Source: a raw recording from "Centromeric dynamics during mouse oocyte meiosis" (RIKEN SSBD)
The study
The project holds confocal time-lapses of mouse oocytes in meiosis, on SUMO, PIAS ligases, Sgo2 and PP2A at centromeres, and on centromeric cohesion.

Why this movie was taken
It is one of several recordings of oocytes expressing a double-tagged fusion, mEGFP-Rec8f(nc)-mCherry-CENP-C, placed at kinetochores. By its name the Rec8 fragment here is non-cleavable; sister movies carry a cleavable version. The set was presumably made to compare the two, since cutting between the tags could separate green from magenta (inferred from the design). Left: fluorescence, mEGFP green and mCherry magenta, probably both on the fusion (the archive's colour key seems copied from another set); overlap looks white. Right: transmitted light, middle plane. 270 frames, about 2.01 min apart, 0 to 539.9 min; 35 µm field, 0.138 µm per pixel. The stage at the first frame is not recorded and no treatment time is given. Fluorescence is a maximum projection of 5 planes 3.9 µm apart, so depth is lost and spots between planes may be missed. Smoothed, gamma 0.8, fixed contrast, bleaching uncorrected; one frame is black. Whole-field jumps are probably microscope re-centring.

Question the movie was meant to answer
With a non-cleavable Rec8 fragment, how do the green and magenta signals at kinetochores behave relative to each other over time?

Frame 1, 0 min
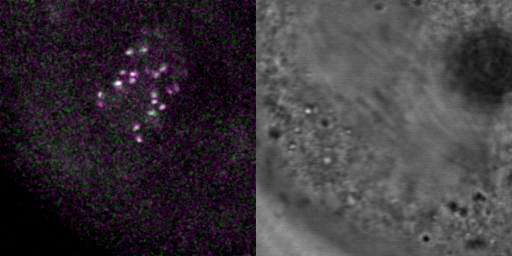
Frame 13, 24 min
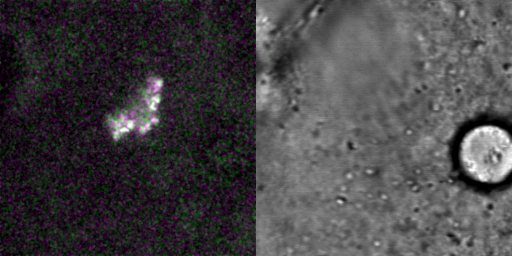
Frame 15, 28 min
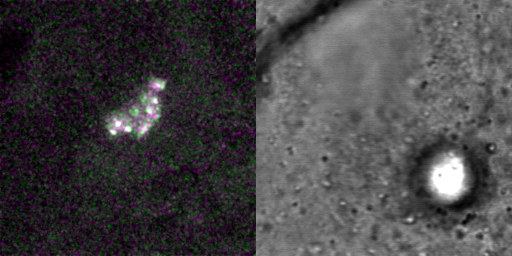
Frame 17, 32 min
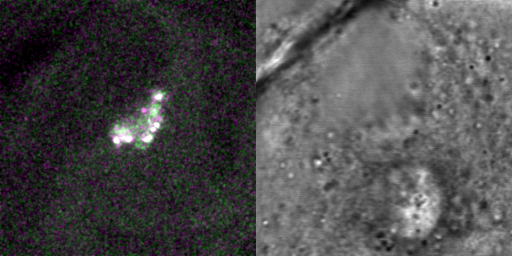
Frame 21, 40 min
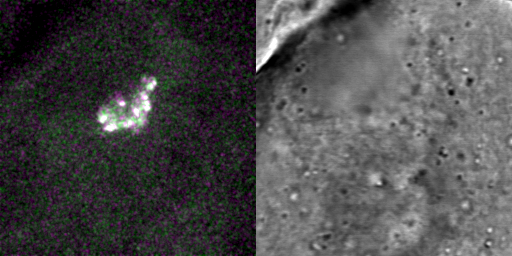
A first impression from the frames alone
Both tags accumulate on interkinetic chromatin, then drop before the chromosomes spread. Notes: summed signal triples from 8 to 24 min, peaks at 46-56 min and loses about a third by 58-62 min while still compact. The frames show haze between kinetochores at 24-60 min and sharp separate kinetochores by 76 min. Crowding alone should not add integrated signal, and an early loss is not explained by spreading. Inference: a reversible low-Cdk1 window may allow the CENP-C fusion to load on kinetochores or chromosome arms. Gathering of chromosomes into sparse planes is the main alternative.

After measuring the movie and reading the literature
Centromere reporter briefly coats chromosomes between meiotic divisions
After the first meiotic division of mouse eggs, an artificial CENP-C reporter showed more signal between the centromeres in six of six eggs and a clear rise in total signal in the three with an uncuttable version, and in two of six it clearly faded before the chromosomes spread out again.

Three limits come first. There is no raw z-stack, no chromatin marker and no Cdk1 readout, so cause and mechanism are untested. Total signal does not rise in every oocyte. The loss of a third that the first reader placed at 58-62 min in this movie is not confirmed.

After anaphase I, mouse oocyte chromosomes stay in a compact mass before rebuilding a spindle. In the main movie both tags rise on the retained set, about 2.5-fold from 8 to 22 min and threefold by 56 min, also with a fixed circle. Signal appears between kinetochores: haze relative to peak goes 0.11, 0.56, 0.18.

Across oocytes, the signal between kinetochores rises in six of six. Total magenta rises clearly in three of three non-cleavable oocytes. Among the cleavable ones it rises modestly in one, within error in one, and falls in one. Kinetochore peaks brighten in only two of six. The secure part is therefore a coat between kinetochores, not extra loading at them.

Could the projection make it? Simulated fixed spots sampled this way give equal mean totals for compact and spread sets, with 6-25% noise per frame. That covers the 14-20% step at 58-62 min, not a sustained 1.6- to 3-fold rise. Broad blur could supply the haze ratio in ncL3 and the cleavable oocytes, but would then predict the same haze in spread metaphase sets, where it is not seen. Depth cannot be excluded oocyte by oocyte.

Loss before spreading is clear in two of six. L1 loses half in 16 min at constant outline with the haze disappearing, and L3 does similarly. In the main movie most of the fall accompanies spreading.

In three of three cleavable oocytes, green falls relative to magenta at anaphase and then returns, faster than in matching windows of non-cleavable oocytes. This suggests replacement by intact molecules. It is not decisive: G/R in non-cleavable ncL4 also climbs, from 0.71 to about 1.05 around anaphase, and absolute green falls in cL13. Magenta haze after cleavage in cL12 suggests the CENP-C half suffices (inference).

I accept a transient chromatin enrichment of this fusion as likely, about 72%. Low Cdk1, specific CENP-C loading and simple stickiness cannot be separated. The nearest paper opened shows CENP-C exchange in fly prophase I oocytes and states that vertebrate CENP-C is dynamic in interphase but stable in metaphase. Mouse CENP-C and separase-sensor passages describe no such coat, and the source paper could not be read. What is left as new is the setting: mouse oocyte interkinesis, for an artificial fusion.

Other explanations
1. Gathering into sparse planes, as the main cause: about 8%. For: plane offset alone gives 6-25% per frame, enough for the 58-62 min step. Against: equal simulated means; ncL3 gains at constant outline.

2. Blur between crowded kinetochores, for the haze: about 12%. For: with broad axial blur the model gives haze/peak 0.41 (95th percentile 0.49) for a compact set and 0.36 (0.45) for the ncL3 shape, so the ncL3 (0.30) and cleavable (0.26-0.39) values lie within it. Against: the same broad blur predicts 0.37 for spread sets, where 0.07-0.14 is seen; sharp blur gives 0.18 and 0.14; ncL4 and ncL1 (0.56-0.60) exceed both. It cannot raise the integrated total.

3. Depth, focus, or overlap of the two sister sets seen end-on: about 8% as the main cause. For: re-centrings occur near anaphase; early cL12 is end-on and may contain both sets; late ncL3 and cL12 may leave the planes. Against: same phase dependence in the three non-cleavable oocytes; ncL1 stays sharp while dimming.

4. Bleaching: cannot raise signal.

5. For green recovery: selective loss of cleaved product over a residual intact pool, or ratio drift as in ncL4, together about 50%.

6. Within real binding: non-specific stickiness of the fusion when mitotic phosphorylation falls, against CENP-C-specific loading; roughly even, not separable here.

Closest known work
- Nearest: PMC10721191 (opened). Drosophila oocyte CENP-C exchanges with the cytoplasmic pool in prophase I; its discussion says vertebrate CENP-C is dynamic in interphase but stable in metaphase, and it cites anaphase/G1 loading in flies. Same: stage-dependent CENP-C turnover. Left as new: a reversible coat between kinetochores in mouse oocyte interkinesis, for a fusion only.
- PMC13679647 (passages read). CENP-C on mouse metaphase I and II kinetochores and mRNA-expressed mNeonGreen-CENP-C filmed from GVBD to metaphase II. Same: cell and kind of probe. Differs: no post-anaphase gain in the passages read.
- PMC12436617 (passages read). Chromosome-tethered Scc1 separase sensor in mouse oocytes. Same: sensor logic. Differs: no reloading described in the passages read.
- PMC4703885 (abstract only). Cdk1 inactivation lets PP1-RepoMan accumulate on chromosomes in anaphase. Differs: protein, mitosis.
- PMC2652116 (abstract only). Several centromere proteins leave at anaphase/telophase I and reload in male mouse meiosis. Differs: sex, proteins, opposite direction.

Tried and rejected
- Loss of a third at 58-62 min in the main movie: 20% at most, partly rebounding, within plane-offset noise.
- Loading at kinetochores themselves: peaks do not rise in 4 of 6.
- Green return as decisive proof of exchange: weakened by G/R drift in non-cleavable ncL4, 0.71 to about 1.05.
- Saturation or mask size as the source of the rise: excluded.
- cL12 and late ncL3 (after f113) as evidence for loss: set aside because the outline shrinks or focus is lost.
- cL13: whether the followed set lies in the oocyte or in a large polar body is unresolved.
- Not opened: 160212_mut_L2 and 160210_L3. The FRAP search was refused.

